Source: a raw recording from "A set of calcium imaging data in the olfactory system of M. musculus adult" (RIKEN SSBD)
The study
The authors use in vivo two-photon calcium imaging at several levels of the adult mouse olfactory system, comparing activity during nasal airflow and during odors at several dilutions.

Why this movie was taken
It is one recording of a concentration series (butyric acid and 'Hex', hexanoic acid or hexanal), apparently the no-odor blank (inferred from the file name). The mouse is tracheotomized, with artificial sniffing, one cycle per 0.6 s (inferred). GCaMP3, brighter when calcium rises, reports mitral/tufted cells, inferred to be dendrites in glomeruli; no structure is labelled. Both panels show the same 509 x 24 µm strip, 0.66 µm per pixel, enlarged 3x. Top: gray fluorescence, fixed contrast, lightly smoothed. Bottom: dF/F against the 48-53 s mean (4 µm blur, detector offset not subtracted): black no change, red +30%, yellow +80%, white +150% or more, blue -25%, cyan -50%. There are 207 frames, 0.106 s apart, each the mean of 3 scans, covering 48.0-69.8 s of a 73 s recording. Stimulus and sniff times are not recorded; about 55 s is the odor onset inferred from other trials. There is no motion or bleaching correction, so movement or drift can also change brightness.

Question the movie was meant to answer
Without odor, does the calcium signal change during artificial sniffing, and if so where and when?

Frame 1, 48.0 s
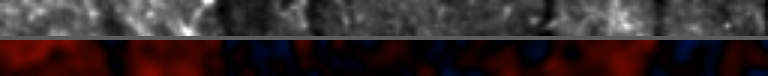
The strip probably crosses several olfactory bulb glomeruli, where mitral and tufted cells spread their apical dendritic tufts. Each glomerulus normally gathers axons from olfactory sensory neurons expressing one receptor type. These axons release glutamate onto the tufts, and the resulting depolarization and spiking let calcium in, which GCaMP3 reports with some lag. Periglomerular and short-axon cells restrain this drive. In other rodent work, airflow alone can excite some sensory neurons, partly through their mechanical sensitivity, so glomeruli can follow sniffing without odor [PMC7378796]. Tracheotomy separates nasal airflow from breathing, and the recording asks whether these dendrites follow the artificial sniffs, about six frames per cycle, when the odor is presumably blank.

The dendrites already differ in calcium state. Bright, tangled processes form patches separated by dark gaps, probably glomerular borders or vessels. Two neighboring patches at one end, an outermost one and one of bright branching processes, and a third toward the other end sit roughly 7-9% above their own 48-53 s mean, while the tissue between them stays near baseline. Because that mean spans about eight sniffs, these patches may be caught in the active phase of a sniff-driven rhythm. One frame cannot separate this from spontaneous activity, movement or slow drift; repeated rises at the sniff period would favor airflow drive.

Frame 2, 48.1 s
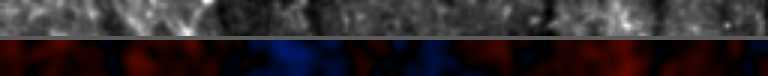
The dendrites show no new rise in calcium in this tenth of a second. The outermost patch and the bright branching processes lose about half of their elevation, falling from 8-9% to about 4%, while the third patch toward the other end stays about 6% above its mean. If this fading is real, calcium is being pumped out or buffered in the first two tufts after a burst of input, with the third lagging; glomeruli that follow sniffing can differ in phase.

A narrow tuft beyond the wide dark gap next to the bright processes slips from its mean to about 7% below it, while the long middle stretch hardly changes. Its dendrites may be ahead of their neighbors in the same falling phase. Inhibition from periglomerular cells could also lower calcium there, but GCaMP3 usually takes several tenths of a second to decay, so photon noise or a slight shift of focus may contribute. One step, about a sixth of a sniff cycle, cannot establish a rhythm.

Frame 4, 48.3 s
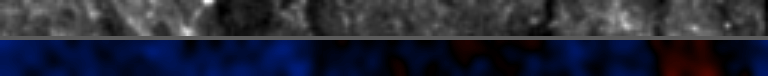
The tufts in the first patches and the third are probably in the falling phase of their activity: as glutamate input wanes, calcium entry drops and clearance wins. The narrow tuft beyond the dark gap falls first, to about 11% below its mean at 48.2 s, followed by the outermost patch and the bright branching processes, which reach about 6% below. The third is near its mean at 48.2 s and about 5% below it by the end, which supports the lag suggested earlier. A smaller patch just beyond the third, across a dark gap, instead sits roughly 4-5% above its mean at 48.2-48.3 s, so its dendrites may be driven later in the cycle. The long middle stretch stays near baseline.

These opposite directions argue against a strip-wide brightness change, and the bright processes keep their positions, so sideways movement looks small. However, the wide dark gap beside the bright processes dims with them, and the fall is quick for GCaMP3, so a focus shift may contribute. A return at the sniff period is still needed.

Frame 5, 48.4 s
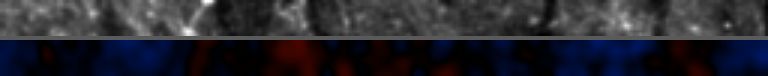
The narrow tuft beyond the dark gap, a separate structure from the first two patches, swings back up from about 9% below its mean to 6% above it. New sensory input probably reopens calcium entry there first. The swing takes one frame, which is quick for GCaMP3, but this tuft was already falling between 48.0 and 48.1 s, ahead of the others, so an early return is what a sniff cycle with a phase lead predicts. The outermost patch and the bright processes recover only partly, to about 2-3% below their means, and the dim gap returns to its mean. A small focus change, perhaps from pulsation, could add to this shared reversal, but it would not by itself explain why one tuft leads.

At the other end, the third patch stays about 5% low, while the small patch beyond it loses about half of its rise. Those dendrites may be on a different phase, but changes of a few percent are close to the frame-to-frame flicker. No sniff rhythm is established yet.

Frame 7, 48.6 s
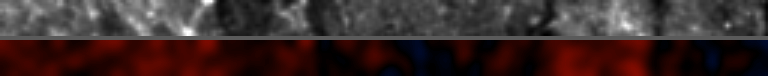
The first patches, the narrow tuft and the third patch have probably received another round of input, reopening calcium entry about 0.6 s after the first elevation, one inferred sniff cycle. The narrow tuft peaks first, about 11% above its mean at 48.5 s. The outermost patch and the bright branching processes are about 5% up by then and 6-9% up at 48.6 s. The third goes from about 5% below to 10% above, becoming uniformly raised only at 48.6 s, so its lag repeats. The middle stretch stays mixed around baseline, and the small patch beyond the third does not join the rise.

This recurrence in the same patches makes airflow-driven sensory input more likely, with the narrow tuft's early upswing as its leading edge. The bright processes hold their positions, but the dark gap brightens with its neighbors, perhaps from their out-of-focus light, diffuse neuropil or a focus shift. Airflow-locked tissue motion would share this period, and one repeat is not yet a rhythm.

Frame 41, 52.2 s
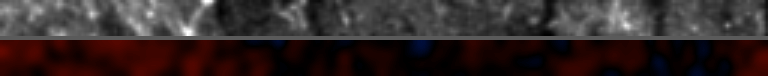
The dendritic tufts are still cycling around the same resting level about six inferred sniffs later, with no sustained rise or loss of calcium. In the cycle ending here, the bright branching processes fall from about 8% above their mean at 51.6 s, and the outermost patch from only about 2%, to 6-10% below at 51.9 s. Both are 6-7% up again by 52.2 s, about 0.6 s after the last high. The narrow tuft recovers first, already about 4% up at 52.0 s, while the third patch is still about 7% down, so its lag recurs; the small patch beyond it is also at its low then. Repeated sensory input with each airflow pulse, followed by calcium clearance, would produce this.

The outermost patch and the bright processes turn together here, but the preceding peak was much weaker in the outermost one, with a fairly sharp border between them. They are probably two glomeruli that share timing and receive different drive. Staggered turning in the other patches is hard to get from a uniform focus shift. Still, the middle stretch and dark gap dip slightly at the trough, so diffuse neuropil signal or a small airflow-locked focus change may contribute.

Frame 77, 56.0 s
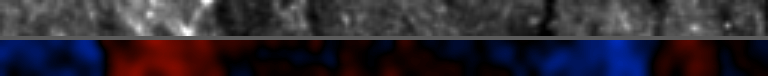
The mitral/tufted dendrites have left their earlier balanced cycle, and neighboring glomeruli are diverging. In the bright branching processes, calcium climbs from about 2% below its mean at 55.4-55.5 s to about 28% above at 55.7-55.8 s, roughly three times earlier peaks, and is still raised by about 11% one inferred sniff after that low. The outermost tuft makes only its usual rise of about 7% and falls again across a sharp border, as expected of a separate glomerulus. The narrow tuft and dark gap peak at about 19% and 15%, also above their usual range, and the near part of the middle stretch reaches about 9%.

The third patch stays below its mean throughout, by about 4-11%, losing its usual peak. Its peaks had already weakened, from about 10% early on to 0-6% since 52.5 s, so some of this fall began before the jump. The small patch beyond it had unusually large cycles near 54.3 and 54.8 s, and is raised at 55.3-55.4 s and again by 56.0 s, out of phase with the bright processes.

Stronger sensory input to one glomerulus, with inhibition or loss of input in another, could explain this. In four odor trials of the same strip, responses start at 55.0-55.3 s in most patches, so this jump comes about one sniff later. That timing suggests an airflow change at valve switching, residual odor, or a mislabeled blank. Opposite changes argue against uniform motion, but a tilt or local focus shift remains possible; one large cycle could also be spontaneous.

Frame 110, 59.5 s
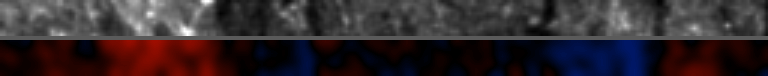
The divergence between glomeruli has outlasted the large cycle at 55-56 s, so that cycle now looks less like a lone spontaneous event. In the bright branching processes, the peaks grew to about 33% at 56.4 s and 37% at 57.0 s, the highest so far, then eased to 25-28%. Calcium still cycles but no longer falls back to its earlier mean: it ebbs from about 28% above at 58.8 s to roughly 8% at 59.1 s, then returns to about 25% by 59.3-59.4 s. Input or excitability there is probably higher, with each pulse arriving before calcium is cleared. The outermost tuft now rises in step to 13-15%, above its usual peaks, but falls back to its mean.

The third patch stays below its mean throughout, at its lowest about 17% down in several troughs between 57.9 and 59.1 s, and roughly 5% down at 59.4-59.5 s. Its dendrites are still modulated, but on a lower floor. Lateral inhibition could do this; weaker sensory drive is at least as plausible, since in anesthetized and awake mice suppressed mitral/tufted calcium nearly always came with reduced glutamate input [PMC8059884]. The small patch beyond peaks at 59.0 and is rising again by 59.5 s, while the bright processes ebb.

The far part of the middle stretch stays near baseline and the near part is only slightly raised. The small patch does not share its neighbor's loss, so bleaching or a simple tilt fits poorly; local focus drift remains possible.

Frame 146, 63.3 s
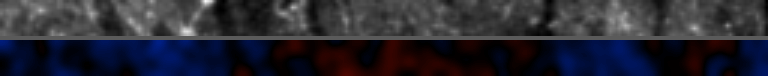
The glomeruli have returned to cycling near their early resting levels, so the divergence that began near 55 s was temporary. It ended differently in the two main patches. The third patch was released abruptly, from about 15% below its mean at 60.9 s to slightly above it at 61.2 s. It then overshot, peaking about 16% above its mean at 61.8 and 62.4 s, higher than before the divergence. The bright branching processes decayed gradually, with peaks of about 24% at 60.0 s, 16% at 61.8 s and 10% at 62.4 s. By the last cycle they swing evenly, from about 6% below their mean at 62.7 s to 6% above at 62.9-63.0 s and 7% below by 63.3 s.

The third patch reaches about 12% at 63.0-63.1 s before falling back, its lag restored, and the small patch beyond it peaks later still, near 63.2 s. In the odor trials, responses begin to fall at about the time of this release, so both events fit the end of a roughly six-second stimulus or flow change. Release from lateral inhibition or a return of sensory drive could produce the overshoot. The abrupt recovery makes bleaching or steady focus drift less likely.

The middle stretch also brightens by about 6% during this cycle, so shared neuropil signal or slight airflow-locked focus change probably still contributes.

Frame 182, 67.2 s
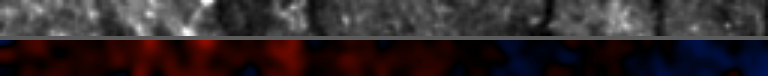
The glomeruli keep cycling at about the inferred sniff period, with no lasting calcium load about 12 s after the supposed onset. The bright branching processes swing from roughly 4% above their mean at 66.5-66.7 s to about 7% below at 66.9 s, and are raised again by about 7% at 67.2 s. The narrow tuft beyond the dark gap recovers early, already about 11% up at 67.1 s. The third patch lags, lowest near 67.0 s and only at its mean at 67.2 s, while the small patch beyond it is slightly raised around 66.8 s, when the bright processes are falling. This order fits recurrent airflow-driven input reaching each glomerulus with its own delay.

The third patch now peaks only about 2% above its mean, yet dips by 9-11%. Its peaks have shrunk steadily over the sniffs since 63 s, from about 12% through 10% and 7% to 5%, so the earlier high peaks were a fading overshoot and not a new stable level. A spent rebound, weaker drive or slight focus drift could explain the decline. The average level of the bright processes is also 2-3% lower than early on. The middle stretch still partly follows the cycle, so some shared neuropil signal or motion remains.

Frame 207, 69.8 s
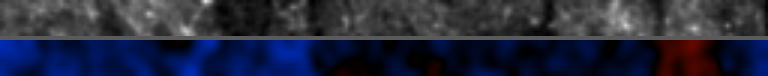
The glomeruli end the recording still cycling with the inferred sniff, each at its own delay. In this last cycle the narrow tuft beyond the dark gap recovers first, about 7% up at 69.5 s and back near its mean by 69.6 s. The bright branching processes stay slightly raised through 69.6 s, while the third patch, lowest at 69.4 s, is modestly raised at 69.6-69.7 s. The small patch beyond it is about 10% up at 69.1-69.2 s, near its mean around 69.4-69.5 s, and about 7% up again at 69.7-69.8 s, just as the outermost patch, bright processes and narrow tuft fall 8-13% below theirs. Its late phase is clear here, although in the first seconds of the recording it skipped some cycles altogether, so its drive was less reliable than its neighbors'.

Staggered sensory input and differing local inhibition could set these delays. The sharp border between opposite-going patches argues against uniform motion, and the processes keep their positions to within a fraction of a micrometer, though airflow-locked tilt or focus change remains possible. The bright processes' peaks recovered to 8-11% between 67.8 and 69.0 s, before a weaker last one. No lasting calcium load remains: even without presumed odor, the main signal is a rhythm with glomerulus-specific timing, plus the temporary divergence near 55 s.

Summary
Each glomerulus gathers input from olfactory sensory neurons of one receptor type. Their glutamate depolarizes mitral/tufted dendrites, calcium enters and GCaMP3 brightens, while local interneurons restrain the drive. From 48 s these dendrites cycled around a nearly steady resting level every 0.60 s, as repeated airflow-driven input followed by calcium clearance would produce. Glomeruli kept different phases: relative to the outermost patch, the narrow tuft led by about 0.05 s, the bright branching processes were nearly in step, the third patch lagged by about 0.07 s and the small patch beyond it by about 0.22 s.

At about 55.6 s calcium in the bright branching processes jumped, and peaks near 56.4 and 57.0 s reached about 33% and 37% above the mean. About twelve raised cycles shrank toward baseline by 62.4-62.9 s. The third patch, whose peaks had already weakened, stayed 5-17% low until it was released abruptly at about 61.1 s, overshot to about 16% at 61.8 and 62.4 s, and then declined. The bright processes ran 2-3% low until about 67 s and then recovered, still cycling at 69.8 s.

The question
Yes, calcium signal changes during artificial sniffing: it oscillates at the inferred sniff period throughout, mostly by 5-10% either side of the mean, in the outermost patch, bright processes, narrow tuft and third patch, and less regularly in the small patch. These sizes are probably underestimates because the detector offset was left in. The middle stretch follows by only 2-3%. The rhythm is present before 55 s, and its fixed delays show where and when each glomerulus follows. However, sniff times are unrecorded. Sideways motion was at most about 0.2 µm with no clear sniff rhythm, but a small airflow-locked focus change could add to the signal. The 55.6-62 s response also looks stimulus-related, so I cannot be sure that this interval was truly odor-free.

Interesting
1. One glomerulus responded for about 6.5 s in a presumed blank. Four odor trials of this strip began responding at 55.0-55.3 s in most patches and started to fall near 61.2-61.5 s, so the blank response starts about one sniff later but spans nearly the same window. The bright processes rose far more with 'Hex' even at 1:8100, so trace odor is plausible. Yet that dilution also raised the third and small patches strongly, which the blank did not, so this does not look like a swapped file from the four trials compared. Residual odor or a valve-related airflow change fits better; I am confident of the rise, not its cause. Record valve, flow and odor concentration over repeated blanks with clean tubing.

2. The third patch lost its peaks while the bright processes were raised, then overshot after 61.1 s. Lateral inhibition with rebound is possible, but confidence is low: with 'Hex' 1:8100 both patches rose together, and glutamate imaging in other mice found that suppressed mitral/tufted calcium nearly always came with reduced glutamate input [PMC8059884]. Reduced airflow or odor drive to that glomerulus may be simpler. Image sensory terminals and dendrites together, and block GABA receptors locally.

3. Glomeruli kept their delays before, during and after the response, and the bright processes dipped slightly below their earlier level for several seconds. The delays may reflect receptor sensitivity or inhibition (moderate confidence); the dip may reflect adaptation or inhibition, but also bleaching or focus drift (low). Vary sniff rate and flow, and add a calcium-insensitive marker to track motion.

